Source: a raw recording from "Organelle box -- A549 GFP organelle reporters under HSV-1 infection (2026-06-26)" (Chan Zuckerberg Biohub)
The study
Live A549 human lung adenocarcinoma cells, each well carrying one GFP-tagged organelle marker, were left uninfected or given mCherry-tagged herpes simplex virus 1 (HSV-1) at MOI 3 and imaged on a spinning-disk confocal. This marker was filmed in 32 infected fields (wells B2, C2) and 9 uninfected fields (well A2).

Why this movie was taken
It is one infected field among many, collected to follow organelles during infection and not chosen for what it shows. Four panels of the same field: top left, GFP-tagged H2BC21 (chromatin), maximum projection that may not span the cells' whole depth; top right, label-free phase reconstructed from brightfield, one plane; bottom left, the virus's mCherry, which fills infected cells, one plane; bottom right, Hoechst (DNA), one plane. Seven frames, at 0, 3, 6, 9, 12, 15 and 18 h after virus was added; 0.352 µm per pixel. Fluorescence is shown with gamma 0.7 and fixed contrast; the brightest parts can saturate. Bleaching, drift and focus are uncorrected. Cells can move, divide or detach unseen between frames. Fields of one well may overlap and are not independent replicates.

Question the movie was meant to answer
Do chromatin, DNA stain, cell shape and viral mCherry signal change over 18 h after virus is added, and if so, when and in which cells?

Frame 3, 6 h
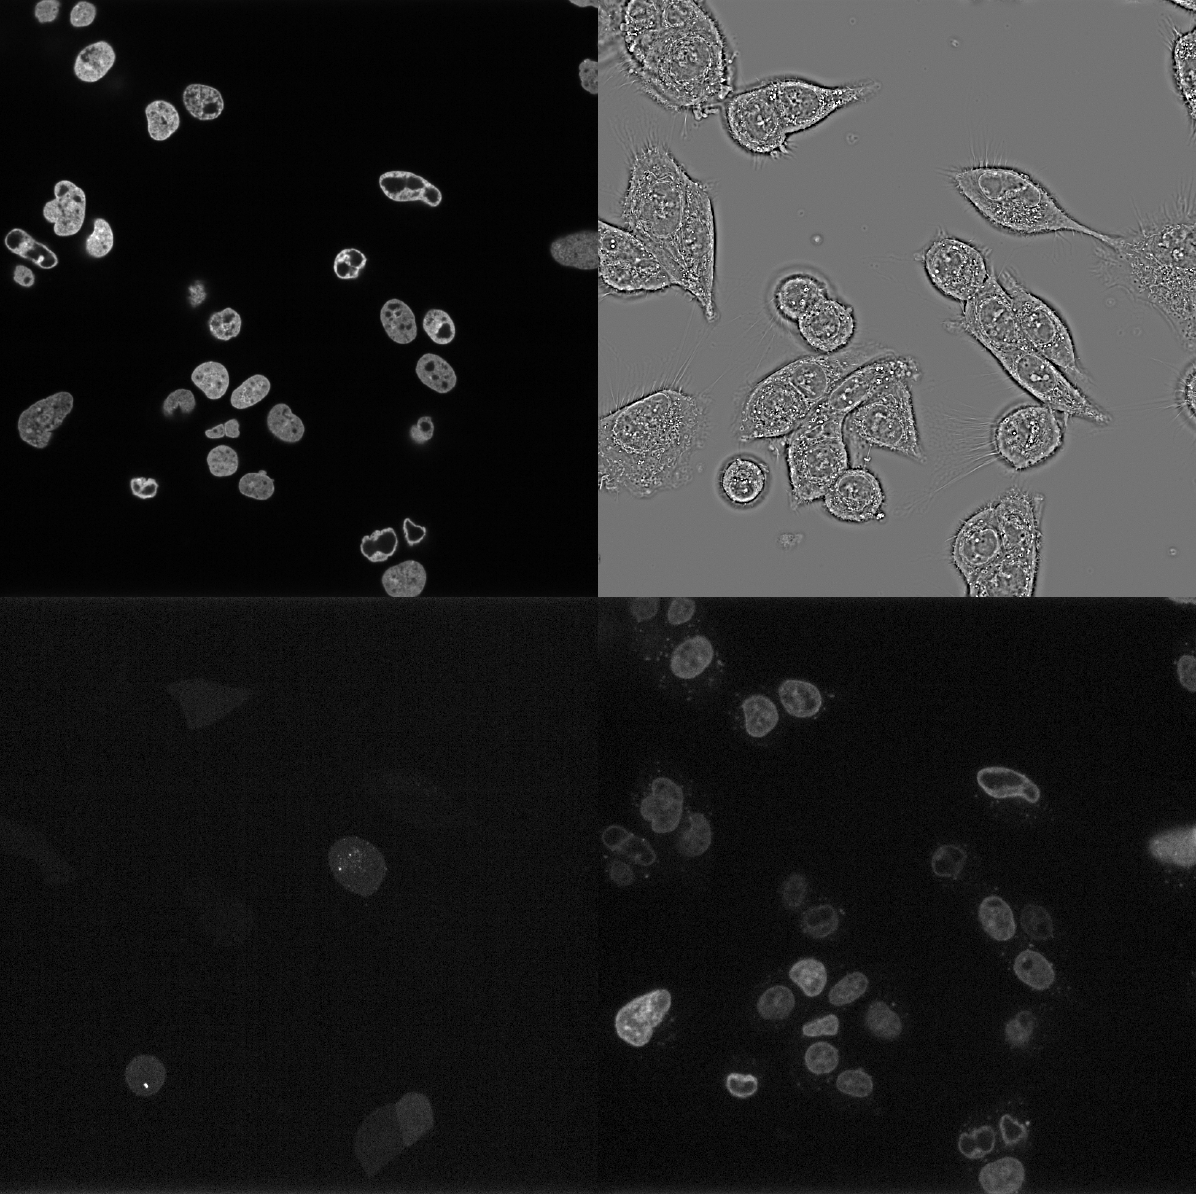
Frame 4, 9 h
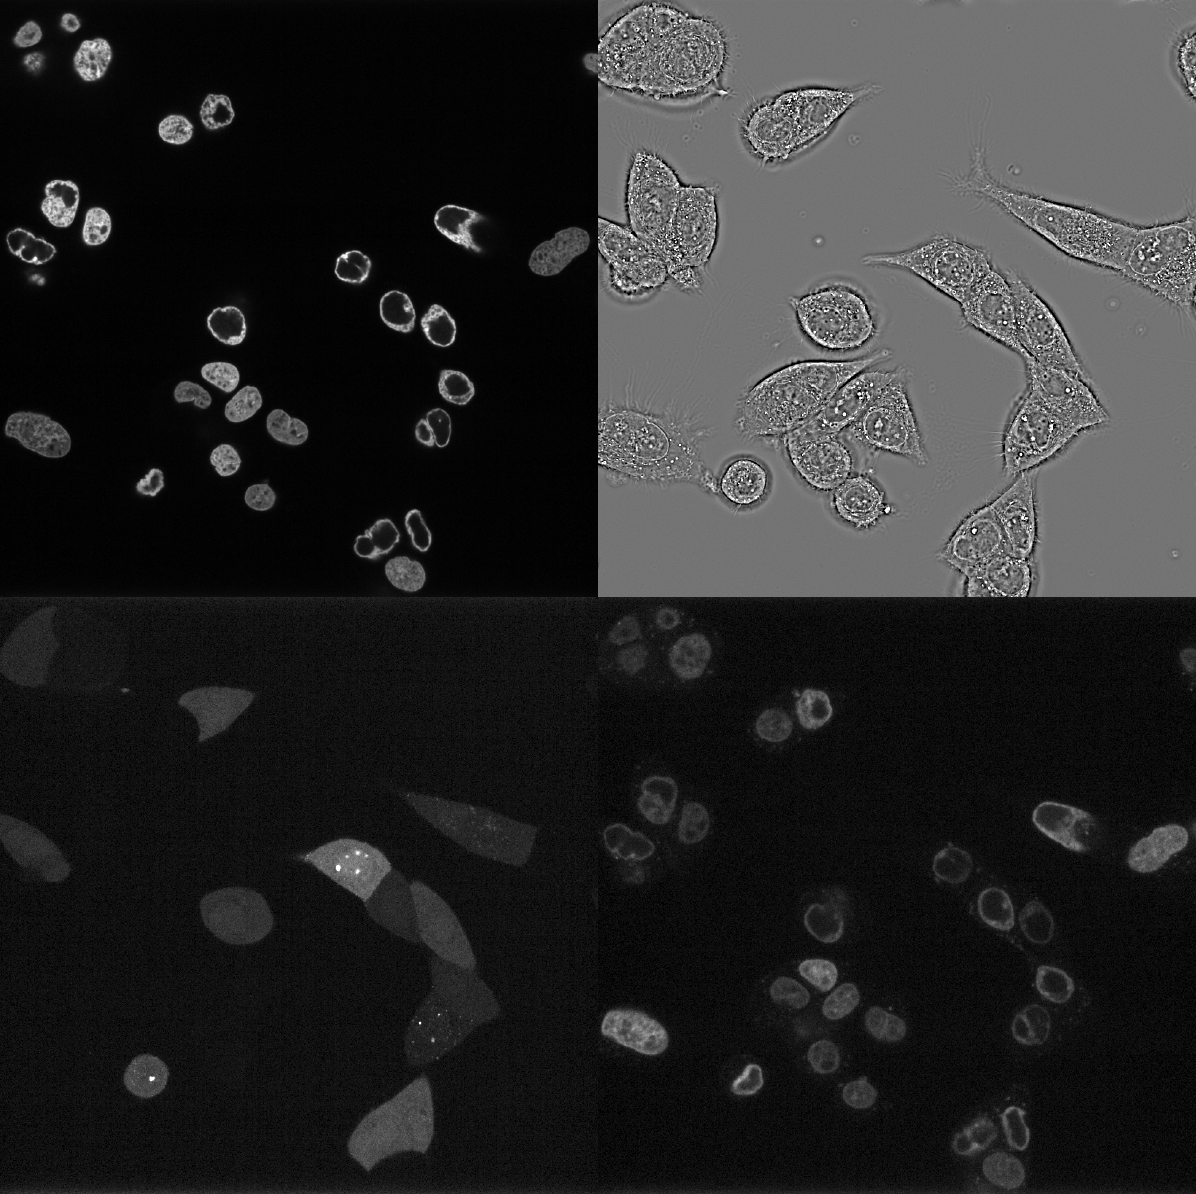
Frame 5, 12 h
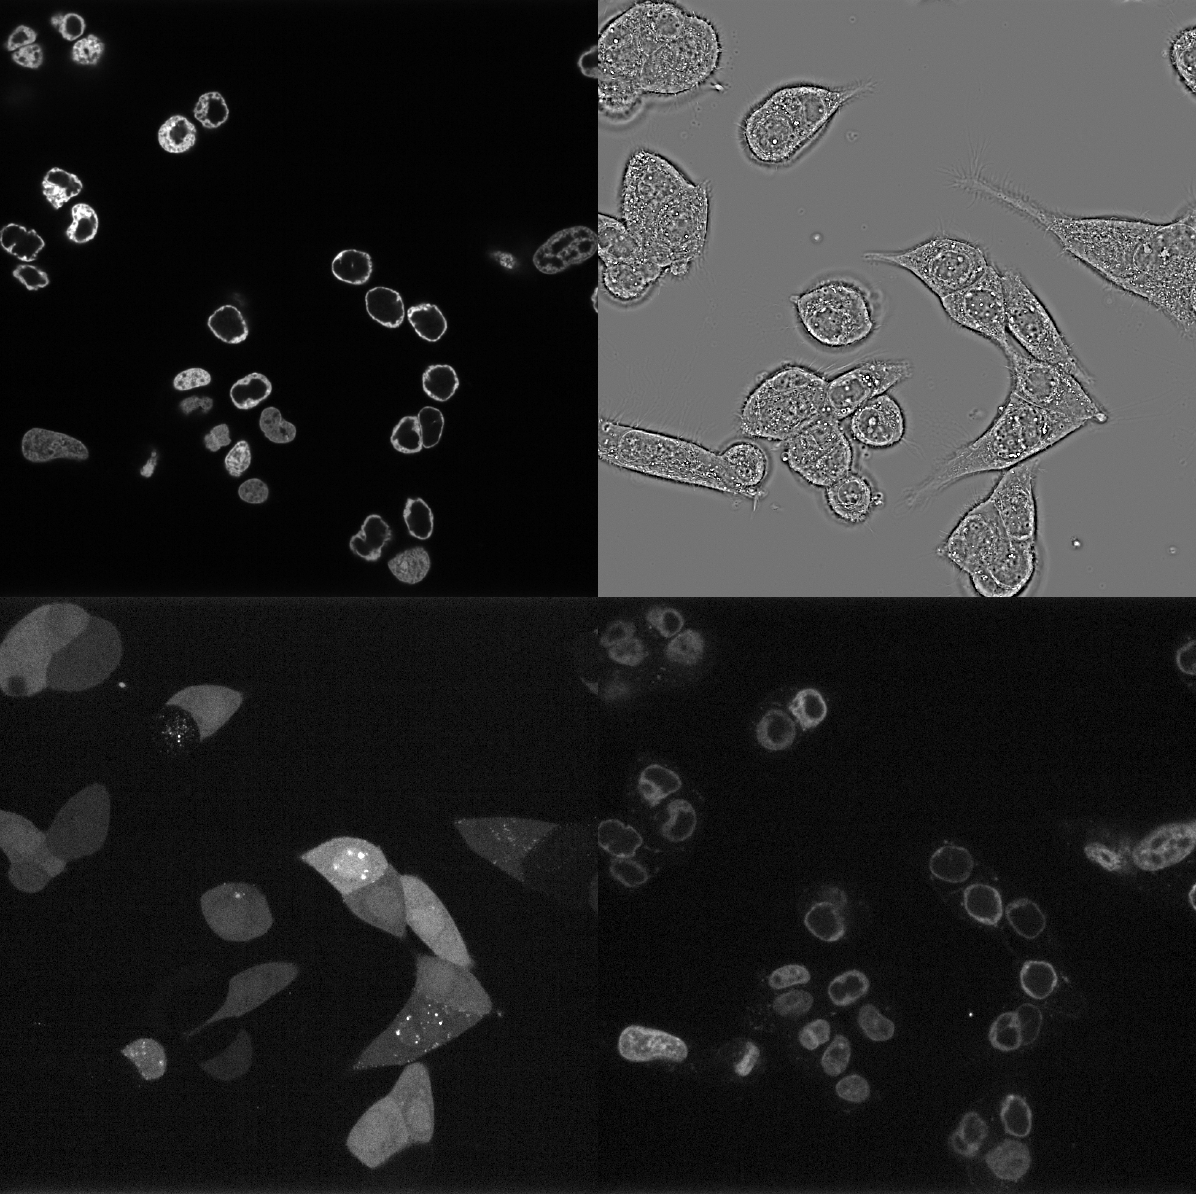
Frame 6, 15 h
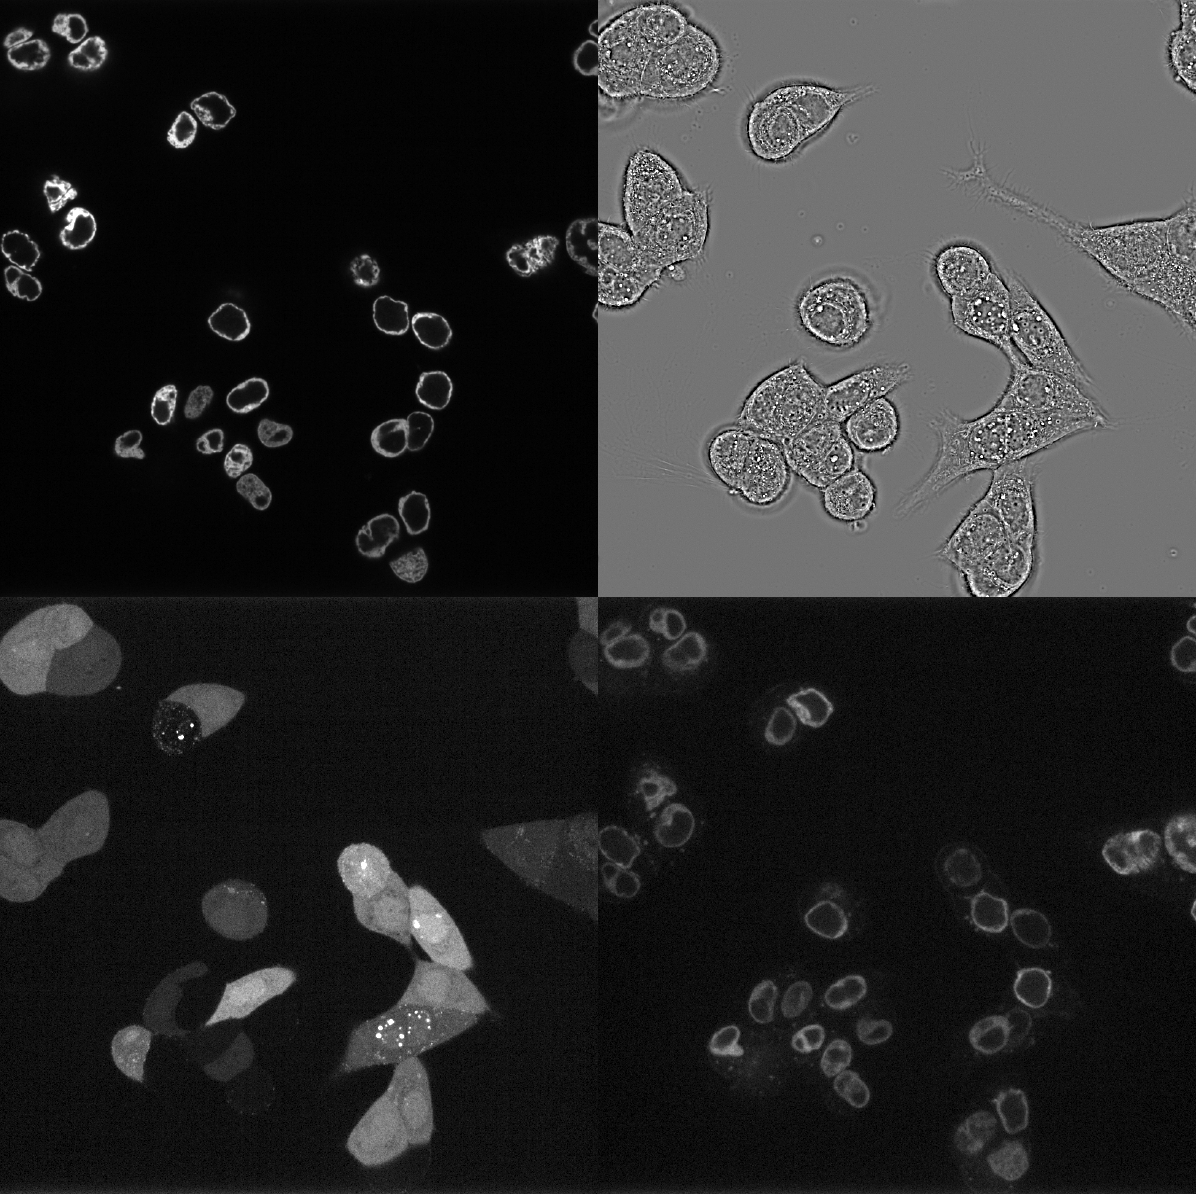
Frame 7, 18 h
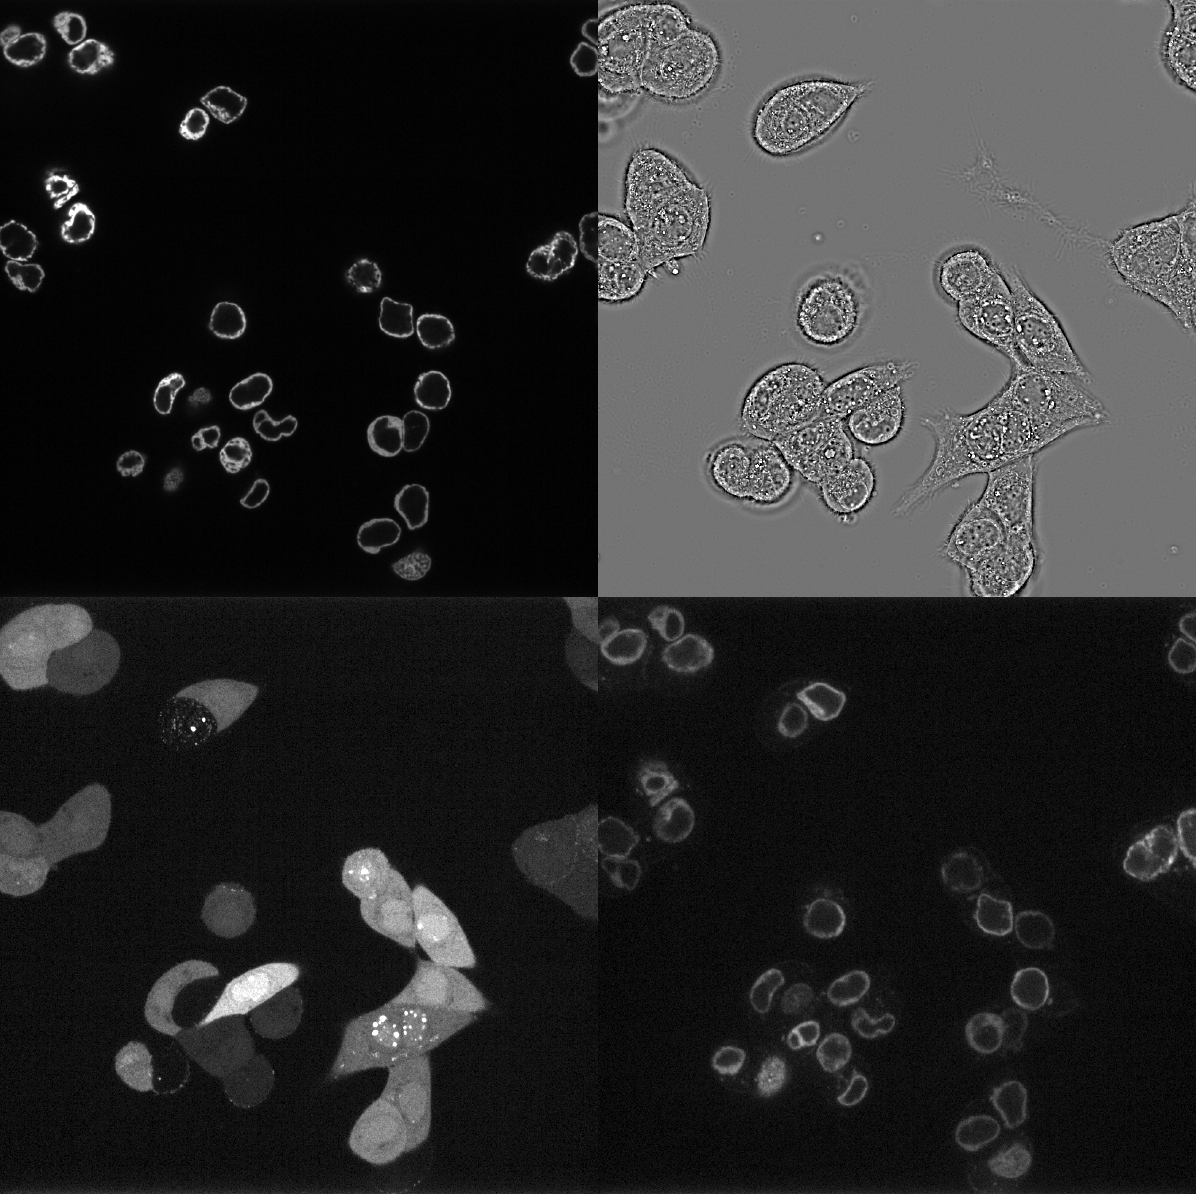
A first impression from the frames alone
Hollow nuclei lacking diffuse reporter keep thick, bright, angular chromatin, unlike the thin smooth rims of mCherry-positive nuclei. Seen: the two clearest hollow nuclei with little or no diffuse mCherry are also among the brightest in H2BC21-GFP. Their chromatin lies in thick bands. The lobed one has a jagged outline in Hoechst at 15-18 h, with a ring around an inner hole rather than only an outer rim. Reporter-rich chain nuclei instead have thin, smooth rims around one cavity. Established: HSV-1 replication compartments usually push host chromatin outward. Inference: these cells may follow a different route, such as stalled or abortive infection with small compartments, infection by a genome with poor reporter expression, or a stress or death response with condensed chromatin. Calling both simply 'infected but reporter-negative' could hide a distinct fate. Only two nuclei are seen, and the GFP panel is a projection with possible saturation.

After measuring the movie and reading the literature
One infected-looking nucleus hollows without any virus reporter
In a herpes-infected culture, two cells with little or no red virus signal have hollow nuclei with bright, rather thick chromatin, but the red neighbour of one is as bright and nearly as thick, so this is probably slow or weakly reported infection in brightly labelled cells rather than a separate fate.

What decides the cause, staining for viral proteins, genomes and caspase, cannot be done here. Shapes are seen; infection of reporter-null cells and any separate fate are not.

HSV-1 normally clears the middle of the nucleus: replication compartments grow and host chromatin is pressed into a shell that smooths (PMC6832731). The first reader proposed that two hollow nuclei without reporter follow another route, because their chromatin is thick, bright and angular.

Only one of the two lacks reporter. The lobed nucleus has a large cavity by 9 h and is, by 15-18 h, a shrunken, jagged body around an inner hole, in GFP and in unsaturated one-plane Hoechst, so projection did not create it. Its cell reads 18.5±0.5 in mCherry at 18 h against 20.1±0.5 in empty background. The upper cell has weak diffuse mCherry from 12 h, the frame in which it hollows, and a smooth outline.

The contrast with reporter-positive cells is weaker than claimed. The brightest hollow nucleus in the field is the lobed one's mCherry-positive neighbour (958 against 935; rim 3.04 against 3.25 px), and that pair was bright from 0 h. Over 97 hollow nuclei at 18 h, brightness is unrelated to mCherry (rho 0.01), although the main field alone showed a negative relation at 12 and 15 h. Thick rims are a normal early stage: 44 of 46 nuclei thinned within 6 h of hollowing, and 34 of 145 reporter-positive hollow nuclei have rims of at least 3.25 px.

Some results go against a purely ordinary reading. The lobed nucleus is 2nd thickest of 18 for its age; clipping explains about 0.2 of its 0.7 px excess. Rims are thicker with less mCherry, in all four infected fields by sign (18 h rho -0.37), and this survives correction for age (-0.32). Nuclear area also falls with lower mCherry, in tracks that include errors: 2 of 13 viewed were partly wrong.

The lobed cell's silence is the odd part. Of 51 tracked hollow nuclei, 49 gained reporter, none more than 3 h after hollowing; 2 never did. The other, in a second well, has one large cavity and an ordinary rim, 8th of 12 for its age. So missing reporter and thick chromatin separate in 1 of 2. No hollow shell was seen in two uninfected fields.

Verdict: the shapes are partly confirmed, the proposed class is not established. Known marginalisation, bright labelling and variable reporter timing are the likeliest account. Reporter-null hollow nuclei deserve a count in all 32 fields.

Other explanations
1. The lobed cell carries genomes that replicate but do not express the reporter (silenced, mutated or lost cassette). For: no signal for at least 9 h after a cavity. Against: reporter genotype and any second viral marker unknown. About 40% as the reason for that one cell's missing mCherry; compatible with the best explanation of its chromatin.
2. A distinct stalled or abortive route with small compartments. For: fragmented cavities, shrinking nucleus, 2nd thickest of 18 at its age. Against: 1 of 2 null nuclei; the other has one large cavity (46%) and an ordinary rim. About 13%.
3. A stress or death response with condensed chromatin. For: the lobed nucleus loses 44% of its area and Hoechst 95th percentile rises from 148 at 6 h to 295 at 18 h. Against: Hoechst also doubles in the mCherry-positive neighbour (118 at 9 h, 245 at 18 h), the cell stays attached and textured in phase, and no very bright fragments appear like those in field_C_2_9 or field_C_2_6. About 12%.
4. Artefact of saturation and projection. Clipping adds about 0.2 px of rim, and a maximum projection can make a tilted or rounded shell look thicker. Against: one-plane Hoechst, unsaturated, shows the same hole and inner ring; the thickness trend remains without saturated nuclei (rho -0.32, p=0.002). About 15% for much of the apparent thickness, near 0% for the hollow shape.
5. mCherry plane misses the cell. Against: one-plane Hoechst shows the nucleus sharply and mCherry fills the touching neighbour up to their border. About 3%, assuming both slices share a focus.

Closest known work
Nearest opened: PMC6832731 (passages). HSV-1 replication compartments push host chromatin, including H2B-ECFP live, to the nuclear edge, and the layer smooths as compartments enlarge. Same: rough, thick shell early, smoother and thinner later. Differs: Vero and B cells, EYFP-ICP4-positive cells, swelling nuclei; no reporter-null cells in the passages read. Left as new: only that 2 of 51 hollow nuclei here had no reporter signal by 18 h.
PMC6570482 (opened, passages): single-cell variability and abortive infection (45% ICP4-negative at 5 h). Same: reporter-negative exposed cells. Differs: fibroblasts; no hollow ICP4-negative nuclei in the passages read.
PMC7948757 (opened, passages): dual reporter (eYFP-ICP0, gC-mCherry) stages infection and shows stages vary between cells at one time. Differs: no chromatin thickness against reporter in the passages read.
PMC12153267 (opened, passages): sorts infected cells, including reporter-negative, by a late reporter. Differs: not a chromatin-shape study in the passages read.
PMC5378911, PMC5473834 (not opened; abstracts): chromatin marginalisation and compaction late in infection.
PMC5138200 (not opened; abstract): the number of incoming genomes that establish infection is limited.

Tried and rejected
- Hoechst outline angularity: mask broke on the visible positive neighbour (solidity 0.57); discarded.
- First automatic tracks: false cavities at 0-3 h from out-of-focus nuclei gave spurious lags of 9-18 h; replaced by onset of a cavity sustained to 18 h.
- Track check by eye: of 13 different tracks shown, 2 are wrong in part. The lobed nucleus is swapped with its neighbour at 0-3 h (hand track used for its own numbers; its 9 h onset is unaffected) and one field_C_2_9 track mixes touching nuclei. So starting brightness and area correlations carry tracking error; 51 counts surviving tracks only, with whole tracks needed from 6 h or earlier.
- Cavity threshold in uninfected fields: 16 of 461 nucleus-frames passed 25%. All 16 were viewed: out-of-focus, merged, dividing-like or coarse-textured; none a hollow shell.
- The 'free' patch used in field_C_2_9 was not cell-free. Rechecked: the null nucleus reads 18.7-20.7 at 12-18 h, at the darkest 2-25% of the smoothed field.
- Brightness as a mark of a distinct class: not supported over four fields.

